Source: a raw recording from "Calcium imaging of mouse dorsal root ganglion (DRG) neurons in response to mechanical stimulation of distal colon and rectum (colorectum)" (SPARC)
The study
The authors remove mouse colorectum with its spinal nerves and attached DRGs (T12 to S1), keep them in warm Krebs solution, and apply mechanical and chemical stimuli to the colorectum to characterise the sensory neurons supplying it and map where they lie.

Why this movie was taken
It is one of many recordings, made ganglion by ganglion, to look for neurons that respond to colorectal stimuli. It shows a live T13 ganglion from a male mouse (9.4 weeks, saline group). VGLUT2 sensory neurons express GCaMP6f, brighter when calcium rises. The stimulus, read from the file name, is probably graded distension (15 to 60 mmHg); onset times are not recorded. Only a small share of the neurons serve the colon. Top: widefield fluorescence, reduced in size. Bottom: the same field aligned, showing each spot's rise over baseline relative to its surroundings (black none, white 4%), lightly smoothed; it hides field-wide changes, and movement, focus shifts or debris can light it up. There are 175 frames, 0 to 34.8 s, one kept in 20, so brief events may be missed. The record's frame rate does not fit this file; scale unknown.

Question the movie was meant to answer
Do any cells in this ganglion change in calcium during the recording, and if so which, when and how often?

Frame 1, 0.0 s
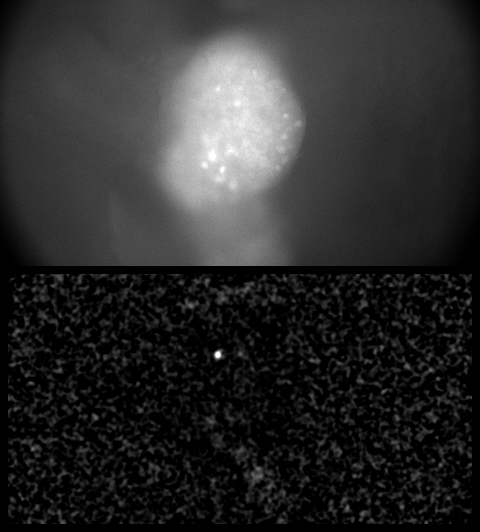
The T13 ganglion houses the cell bodies of sensory neurons whose axons split, one branch running to the periphery and the other to the spinal cord. In a colon afferent, stretch of the gut wall opens mechanically gated channels at the endings, and spikes travel past the soma on their way to the cord. When spikes invade the soma, voltage-gated calcium channels open and GCaMP6f brightens, then dims over a second or so as calcium is pumped out. Distension therefore asks which few of these cells serve the colorectum; most probably supply skin, muscle or other organs and should stay quiet.

The ganglion is largely at rest now, with one exception. A single small neuron in its upper part, already a distinct point in the fluorescence view, stands well above its own baseline, so its calcium is probably raised as recording begins. Whether that is ongoing firing, an earlier response or a spontaneous event cannot be told from one frame. The brighter cluster toward the nerve end barely registers as change, so those cells have high steady fluorescence, from more indicator, higher resting calcium or sharper focus, rather than a rise. The faint, diffuse patch near the nerve exit is not cell-shaped and may reflect slight movement.

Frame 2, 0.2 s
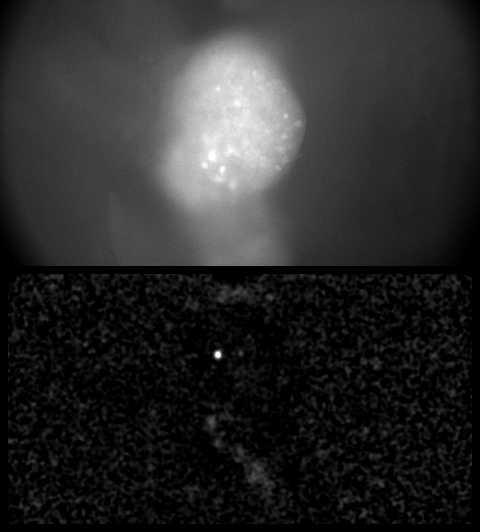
The same upper neuron still holds its calcium above baseline, and no other cell has clearly joined it. Its signal stays compact and in place across both frames, which argues against a one-frame flicker or drifting debris and fits a real calcium elevation in one soma. Persistence over this short step is expected even if firing has already stopped, because GCaMP6f releases calcium and the cell clears it over several such intervals. Continued spiking and a slow decay therefore still look alike; a steady fall in the coming frames would favour decay.

The neurons of the bright cluster and along the ganglion's side remain near baseline. The faint haze now extends from the cluster to the nerve exit, with a weaker patch at the opposite edge of the ganglion. Its diffuse, edge-following shape suggests slight tissue movement or a focus shift more than firing in many cells.

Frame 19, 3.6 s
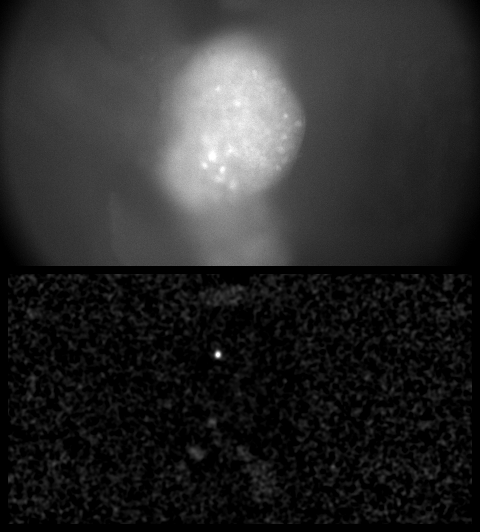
The upper neuron keeps most of its calcium but is already losing it slowly. Its soma stays compact and well above baseline for more than three seconds, while its fluorescence gain shrinks by roughly a fifth. In DRG somata GCaMP6f usually returns to baseline within 1 to 2 s of a spike (PMC6513768), so one short burst should largely have cleared by now. That weakens the simple-decay reading and favours continued, perhaps slackening, spiking or otherwise sustained calcium entry; a large earlier load being pumped out slowly remains possible. With no stimulus timing, the activity cannot be tied to distension.

Two faint, compact spots rise together by about 0.9% in the upper ganglion, one on its upper flank from 2.4 to 3.2 s and one between it and the upper neuron from 2.2 to 2.8 s. They could be a few spikes in two weakly firing or out-of-focus cells.

A faint, blurred patch appears beside the bright cluster by 2.8 s and has strengthened by 3.6 s. No sharp soma lies there, so it could be a weak rise in a deeper, out-of-focus neuron or slight tissue movement. The haze toward the nerve exit weakens, without the cluster's cells clearly activating. Most visible neurons remain quiet.

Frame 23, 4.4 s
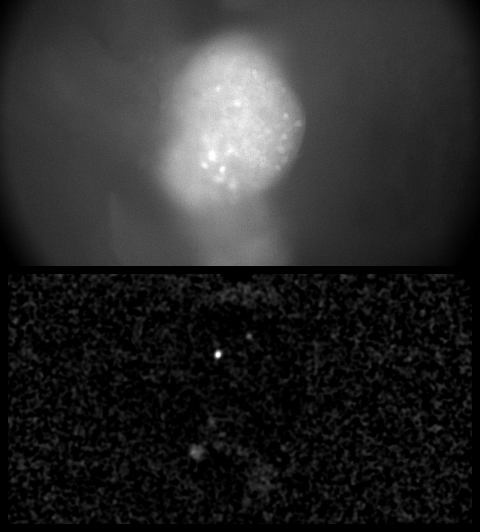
The upper neuron still holds most of its calcium past four seconds, having lost only about a quarter of its initial fluorescence gain. So slow a decline further favours ongoing, slackening spiking or sustained calcium entry over clearance of one brief burst.

A second source of calcium may be building beside the bright cluster. The blurred patch there strengthens from about 1.1 to 1.4% and becomes rounder by 4.2 to 4.4 s, while the haze at the nerve exit does not grow with it. That local, gradual gain makes a deeper, out-of-focus neuron more likely than tissue movement, but no sharp soma lies there to confirm it. The brightest cluster cell shows only a faint signal that does not grow, so slight movement of its bright edges could account for it.

The small spot on the ganglion's upper flank returns at 4.4 s, in the same place where it faintly rose between 2.4 and 3.2 s, just beside a bright soma. A second rise at one point, with the tissue still, makes a weakly firing cell more likely than a shift. The other visible neurons stay quiet.

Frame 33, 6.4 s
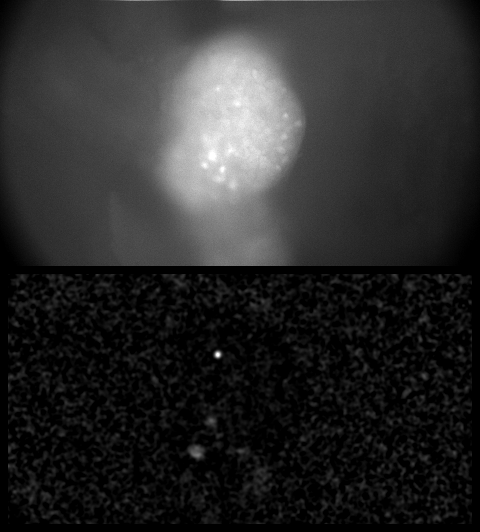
The upper neuron is still well loaded with calcium at 6.4 s but continues to lose it, its fluorescence gain now about two thirds of what it was at the start. The fall is gradual and unbroken by any new upstroke, as expected if firing slackens and pumps slowly win. It is not simple bleaching or drift, because the ganglion's steadily bright somata barely dim over the same period and the tissue stays still.

The blurred source beside the bright cluster builds to a peak of about 1.7% near 5.8 s and then eases slightly. A smooth rise over three seconds in one place, without matching change around it, fits a deeper neuron whose calcium is raised better than a lasting shift of the tissue.

The flank spot peaks at 4.6 s at about 1.2% and falls after 5.0 s, briefly joined by a weaker spot between it and the upper neuron; only a trace of the flank spot is left by 5.4 s. The same pair rose together before, between about 2.2 and 3.2 s, which makes two weakly active cells more likely than slight movement, although haze along the ganglion's far edge fades over a similar period. The other visible neurons stay quiet.

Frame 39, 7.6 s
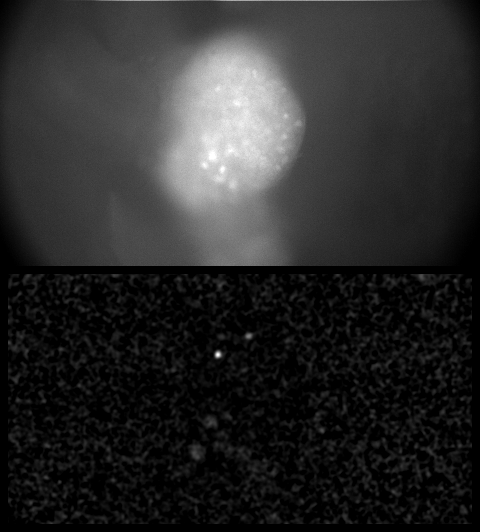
A small neuron on the ganglion's upper flank is loading with calcium, in the place where brief spots rose at 2.4 to 3.2 s and 4.4 to 5.0 s. It emerges at 6.6 s, strengthens to about 1.7% by 7.4 s and is still raised at 7.6 s. A single spike would brighten GCaMP6f faster than this, so a short train of spikes could explain the build-up. The signal sits on a small, dim soma beside a much brighter one, and that bright neighbour does not change; with the tissue still, a third rise in place makes a repeatedly firing neuron the best reading and movement a poor one.

The upper neuron remains elevated but lower than at 6.4 s, continuing its slow calcium clearance. The blurred source beside the bright cluster also fades, from about 1.5 to 0.9%, as a deeper neuron recovering would. Other visible neurons show no clear rise.

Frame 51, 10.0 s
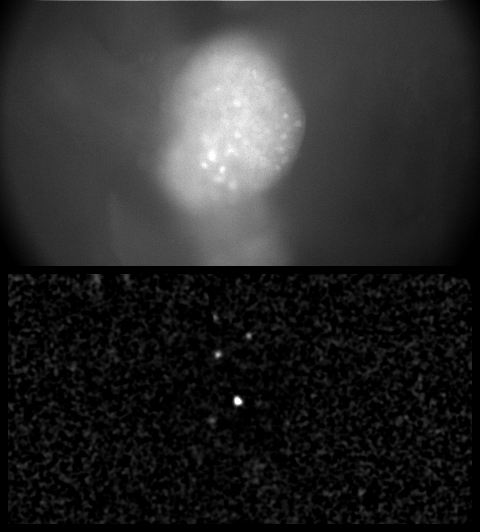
A new neuron has fired in the middle of the ganglion, the clearest onset so far. After only a faint rise by 9.2 s, it brightens steeply from 9.4 s and peaks at 10.0 s, about 7% brighter than its surroundings at rest, and its soma now stands out in the fluorescence view where it did not at 7.6 s. That rapid rise, on a visible cell and without matching change in its neighbours, fits spikes invading one soma and opening its calcium channels. One spike in these somata usually adds a little more than 3% (PMC6513768), so a short burst of a few spikes is enough. Whether distension drove it is unknown.

The flank source has a second, larger swell that peaks at 9.2 s at about 2.4%, then weakens. Repeated swells in one soma fit intermittent trains of spikes. Close to the upper neuron, toward the ganglion's top, a neighbouring spot rises briefly by about 1% from 7.8 to 8.4 s, perhaps one or two spikes in a slightly out-of-focus cell. The upper neuron itself dims clearly by 10.0 s, supporting slow calcium clearance with no new burst. The blurred source beside the cluster is essentially gone. A faint spot near the ganglion's top, from 9.6 to 10.0 s, has no clear soma and remains uncertain.

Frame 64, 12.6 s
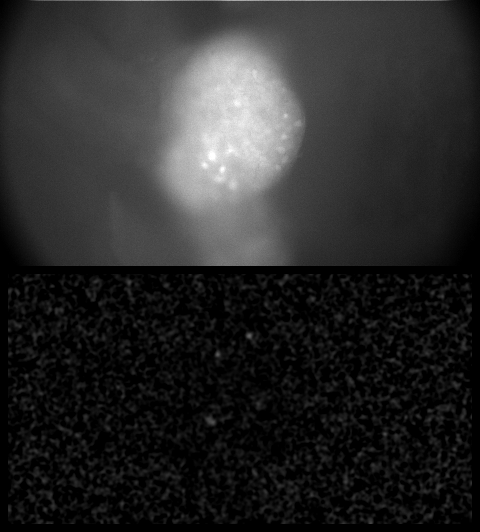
The middle neuron has finished a brief calcium transient and returned to rest. Its signal is still strong at 10.4 s, halves by 10.8 s, is a quarter of its peak at 11.2 s and is nearly gone by 11.8 s, and its soma has sunk back into the background fluorescence. Such quick recovery fits a short burst followed by pumping of calcium out of the cytosol and its release from GCaMP6f, with little further spiking.

The upper neuron, by contrast, is still slightly raised at 12.6 s after a long, gradual decline. If its clearance is similar, its slow course suggests that firing tapered off rather than stopped abruptly.

The flank source falls to about a quarter of its peak by 11.6 s without fully clearing, then rises again to 1.4% at 12.2 s and is still raised at 12.6 s. Another rise in the same soma, in still tissue, fits a neuron firing weakly and repeatedly. A faint signal over the brightest cluster cell may be slight movement. The spot near the top did not last, so it is not counted.

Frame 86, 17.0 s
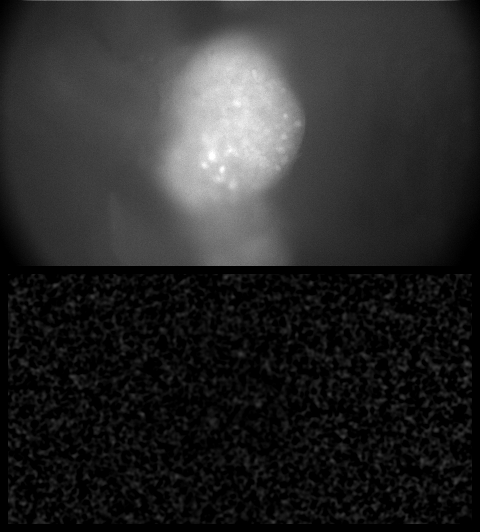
The ganglion has settled into its quietest period so far, with the earlier active cells near baseline. The upper neuron is down to about 0.7% at 13.4 s and trails off through 0.4% at 15.0 s until it is lost by about 17 s; the flank source drops below the noise by 14.0 s. For the upper neuron this completes the long decline, as expected if firing stopped and the remaining calcium was pumped out. The flank source's modest recovery at 12.2 to 12.6 s did not build, so it was at most a few spikes.

The middle neuron gives one small rise of just under 1% near 14.4 s, in the same soma that fired at 10 s, perhaps a single spike. A fainter spot beside it appears at the same time and again, a little more clearly, from 16.0 to 16.8 s. Its return to about the same place hints at a second, weakly firing neuron, though it barely exceeds the noise and is not counted. The dim signal at the bright cluster broadens, then fades without a sharp rise, more like slight movement than firing. With stimulus timing unknown, this lull cannot be assigned to a pause in distension.

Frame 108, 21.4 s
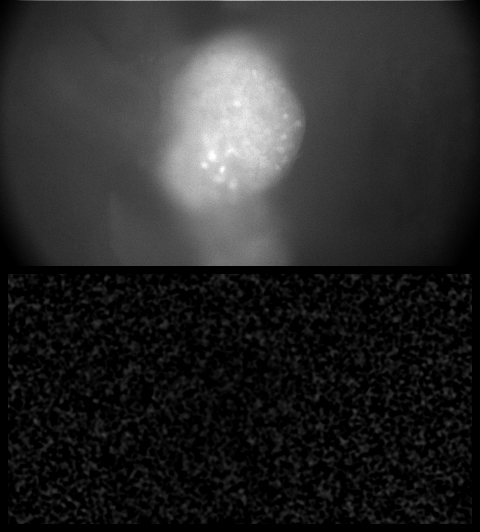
The ganglion stays largely at rest from 17.0 to 21.4 s, but two cells keep firing weakly and in turn. The upper neuron's neighbour, toward the ganglion's top, rises by about 1% at 17.8 to 18.2 s and again at 20.0 to 20.4 s, each time for roughly half a second. The flank source rises by about 0.9% at 18.8 to 19.6 s and again at 20.8 to 21.2 s. Each signal is small, but both return to spots that had been active earlier, in still tissue, so isolated spikes in two sensory neurons are more likely than noise.

The upper and middle neurons remain at baseline after their earlier transients, so neither has fired again strongly enough to register. The weak spot beside the middle neuron does not return as a lasting signal, so it gains no support as an active cell.

The bright cluster's somata keep their high fluorescence without any rise, again pointing to steady indicator signal, resting calcium or focus rather than firing. Isolated spikes elsewhere could still be missed. Without stimulus times, this low activity may mean no distension, no responsive afferents, or ongoing spontaneous discharge.

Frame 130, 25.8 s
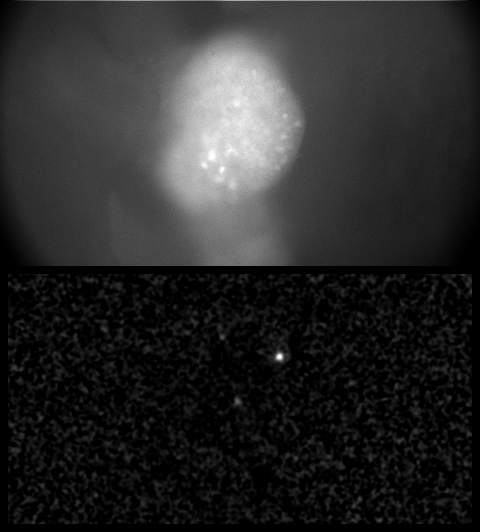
The lull has ended, and several neurons now fire in quick succession. The flank source swells first, from 22.2 to 24.0 s, peaking at 23.2 s at about 1.8%. The middle neuron, the same soma that fired near 10 s, then gives a second clear burst: it rises from 23.4 s, peaks at 24.0 s at about 2.5%, falls to a fifth of that by 25.0 s and is climbing again at 25.8 s, the start of a third.

The strongest response comes from a new neuron, nearer the ganglion's edge on the same flank. It is at baseline at 23.6 s, clearly raised by 24.2 s, pauses near 24.8 s and is still loading at 25.8 s. GCaMP6f responds to one spike within a fraction of a second, so a stepwise climb of almost two seconds points to repeated spikes adding calcium faster than the cell clears it. It lies several soma widths from the flank source, which is dimming as this cell brightens, so they are two neurons.

The upper neuron's neighbour flickers by about 1% near 21.8, 23.4 and 25.6 s, fitting slow, regular spiking. Staggered timing, compact somata and quiet ganglion edges argue against tissue movement. Staggered recruitment could reflect rising distension, but unrelated spontaneous firing fits equally well.

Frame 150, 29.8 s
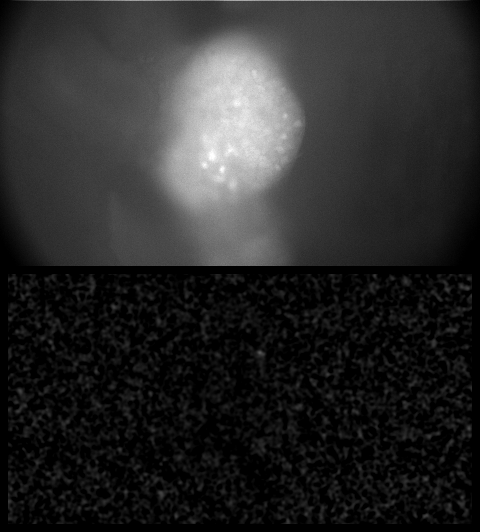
The flank neuron has stopped firing and cleared its calcium, completing a transient of roughly four seconds. It peaks at 26.0 s, about 5.5% brighter than at rest relative to its surroundings, is half cleared by 27.2 s, a trace at 28.0 s and close to baseline by 28.6 s. That fall fits pumps removing calcium once spiking ended, unlike the upper neuron's long early decline.

The middle neuron completes its third burst alongside it, peaking at 26.4 s at about 2.3% and nearly clearing by 27.4 s, then gives a small rise of under 1% near 28.8 s. The signal falls on the same soma as the bursts at 10 and 24 s, so this is one cell firing repeatedly.

A blurred patch beside the flank neuron from 26.4 to 27.2 s keeps growing while that soma dims, so it is not simply its scattered light; a deeper neuron could explain it. In the same moments the upper neuron rises faintly again, by about 0.8%, and a spot near the top returns at 27.2 s where one appeared near 9.8 s. A faint signal inward of the flank neuron builds to about 1% at 29.6 s. So many small rises around 26 to 27 s could mark a shared stimulus or mere coincidence.

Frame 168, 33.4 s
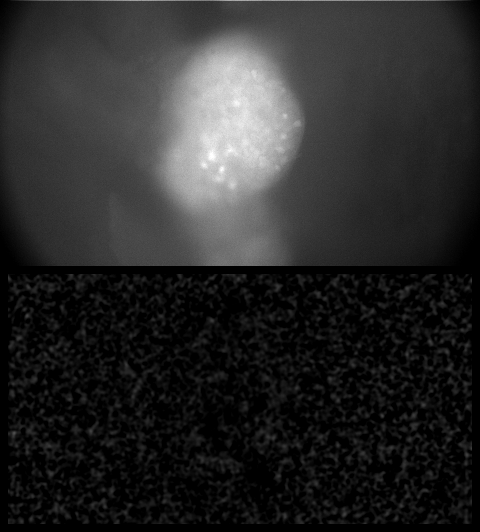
The ganglion is back near rest, and no neuron shows a strong calcium rise from 29.8 to 33.4 s. The flank and middle neurons both stay at baseline after their bursts, so neither has resumed firing strongly enough to register.

The upper neuron's neighbour rises again by about 1% near 31.0 and 32.2 s, each time for a few tenths of a second. It has done the same repeatedly since 8 s, so this is probably one neuron giving isolated spikes. The faint spot inward of the flank neuron fades slowly after 29.8 s, is renewed to about 0.9% near 31.6 s and sinks toward baseline by 33.4 s. That slow course hints at weak firing in a cell out of focus, but it barely exceeds the noise and is not counted. The trace of haze at the bright cluster by 33.4 s is too diffuse to mark a soma.

This second lull shows that the stronger cells fire in separate episodes rather than continuously, while at least one weak cell keeps ticking over. Repeated distension could pace the episodes, as could intermittent spontaneous firing; without stimulus times, neither can be chosen.

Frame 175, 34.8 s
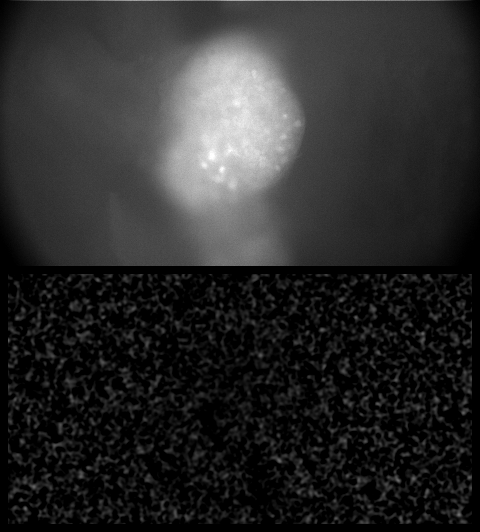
The ganglion ends the recording at rest: no neuron shows a convincing calcium rise from 33.4 to 34.8 s. A faint spot at the ganglion's top edge at 33.6 s is nearly gone by 33.8 s and lies on no clear soma, so it is not counted. The grainier final view covers empty background as well as tissue, which makes it noise rather than firing.

Over the whole movie, only a few cells changed. The upper neuron began raised and cleared its calcium over about 15 s. The middle neuron fired three clear bursts, peaking near 10.0, 24.0 and 26.4 s. The flank source swelled weakly seven times between 2.4 and 24 s, most strongly near 9.2 and 23.2 s. The flank neuron, a different cell nearer the ganglion's edge, fired one strong train from about 24 to 28 s. A neighbour of the upper neuron gave about eight small, brief rises, and a blurred source beside the bright cluster rose and fell between about 2.8 and 9.4 s. The bright cluster never clearly fired. Such sparse activity fits the few colon afferents expected here, but without stimulus times it could equally be spontaneous.

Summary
Sensory neurons in this T13 ganglion carry signals from peripheral tissues to the spinal cord. When spikes invade a soma, voltage-gated channels admit calcium and GCaMP6f brightens; pumps then clear it. Only a few cells did this. The upper neuron began with raised calcium, lost it steadily from the first seconds and was lost in the noise after about 14 to 17 s. A flank source swelled weakly and repeatedly between 2.4 and 24 s, most at 9.2 and 23.2 s. A middle neuron fired a brief burst from 9.4 to about 11.6 s and, after a lull, two smaller ones peaking at 24.0 and 26.4 s. A flank neuron, nearer the ganglion's edge than the flank source, loaded strongly from 24 s, peaked at 26.0 s and cleared by about 28.5 s. A neighbour of the upper neuron gave small, half-second rises, and a blurred source beside the bright cluster rose and fell between 2.8 and 9.4 s. The ganglion ended at rest.

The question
Partly answered. Yes, calcium changes in a few cells. The upper neuron shows one prolonged elevation, its onset unseen, and perhaps a faint return near 27 s. The middle neuron shows three clear bursts (10.0, 24.0 and 26.4 s) and the flank neuron one transient (24.0 to 28.2 s). The flank source rose about seven times (2.4 to 3.2, 4.4 to 5.0, 6.6 to 11.4, 11.8 to 13.4, 18.8 to 19.6, 20.8 to 21.2 and 22.2 to 24.0 s). Less certainly, the upper neuron's neighbour rose about eight times by 1% each (8.2, 18.0, 20.2, 21.8, 23.4, 25.6, 31.0 and 32.2 s). The blurred source is probably a deeper neuron: in a recording of the same ganglion at a deeper focus, a compact, strongly active soma lies at that spot. Brief events may be missed, and without stimulus onsets none of these cells can be called distension-responsive from this movie alone.

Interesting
1. The flank neuron may follow the stimulus. In the other distension recording of this ganglion, at a deeper focus, it again fires once, peaking at 25.6 s against 26.0 s here; in a shear recording it is silent then and rises only near the end. Earlier work with this method used 5-s steps from 15 to 60 mmHg (PMC6513768), so a late response could mean a high threshold. Confidence is moderate for the repeat, low for the cause, since two runs may match by chance. Repeat distensions with logged onsets and pressures.

2. The upper neuron took about 15 s to recover, the middle neuron under two, close to the 1 to 2 s known for DRG somata after a spike (PMC6513768). The difference is not bleaching, since steadily bright somata faded much less. It could reflect tapering versus abrupt firing, as in slowly and rapidly adapting afferents, or different calcium clearance. The steadily bright cluster never clearly fires and may hold more indicator or be damaged. The difference is fairly sure, the cause unknown. Record spikes during imaging, deliver matched nerve-evoked trains, and apply a viability dye.

3. The flank and middle neurons were active together from 24 to 27 s, though apart, and the middle neuron also fired alone near 10 s. They could share a stimulus, be coupled through satellite glia, or coincide by chance. Coupling is the weaker idea: dye injection found no neurons coupled to other cells in 3-month-old mice (0 of 148, PMC9916822), and this mouse is younger. Confidence is low from one episode. Retrogradely label colon afferents and block gap junctions.

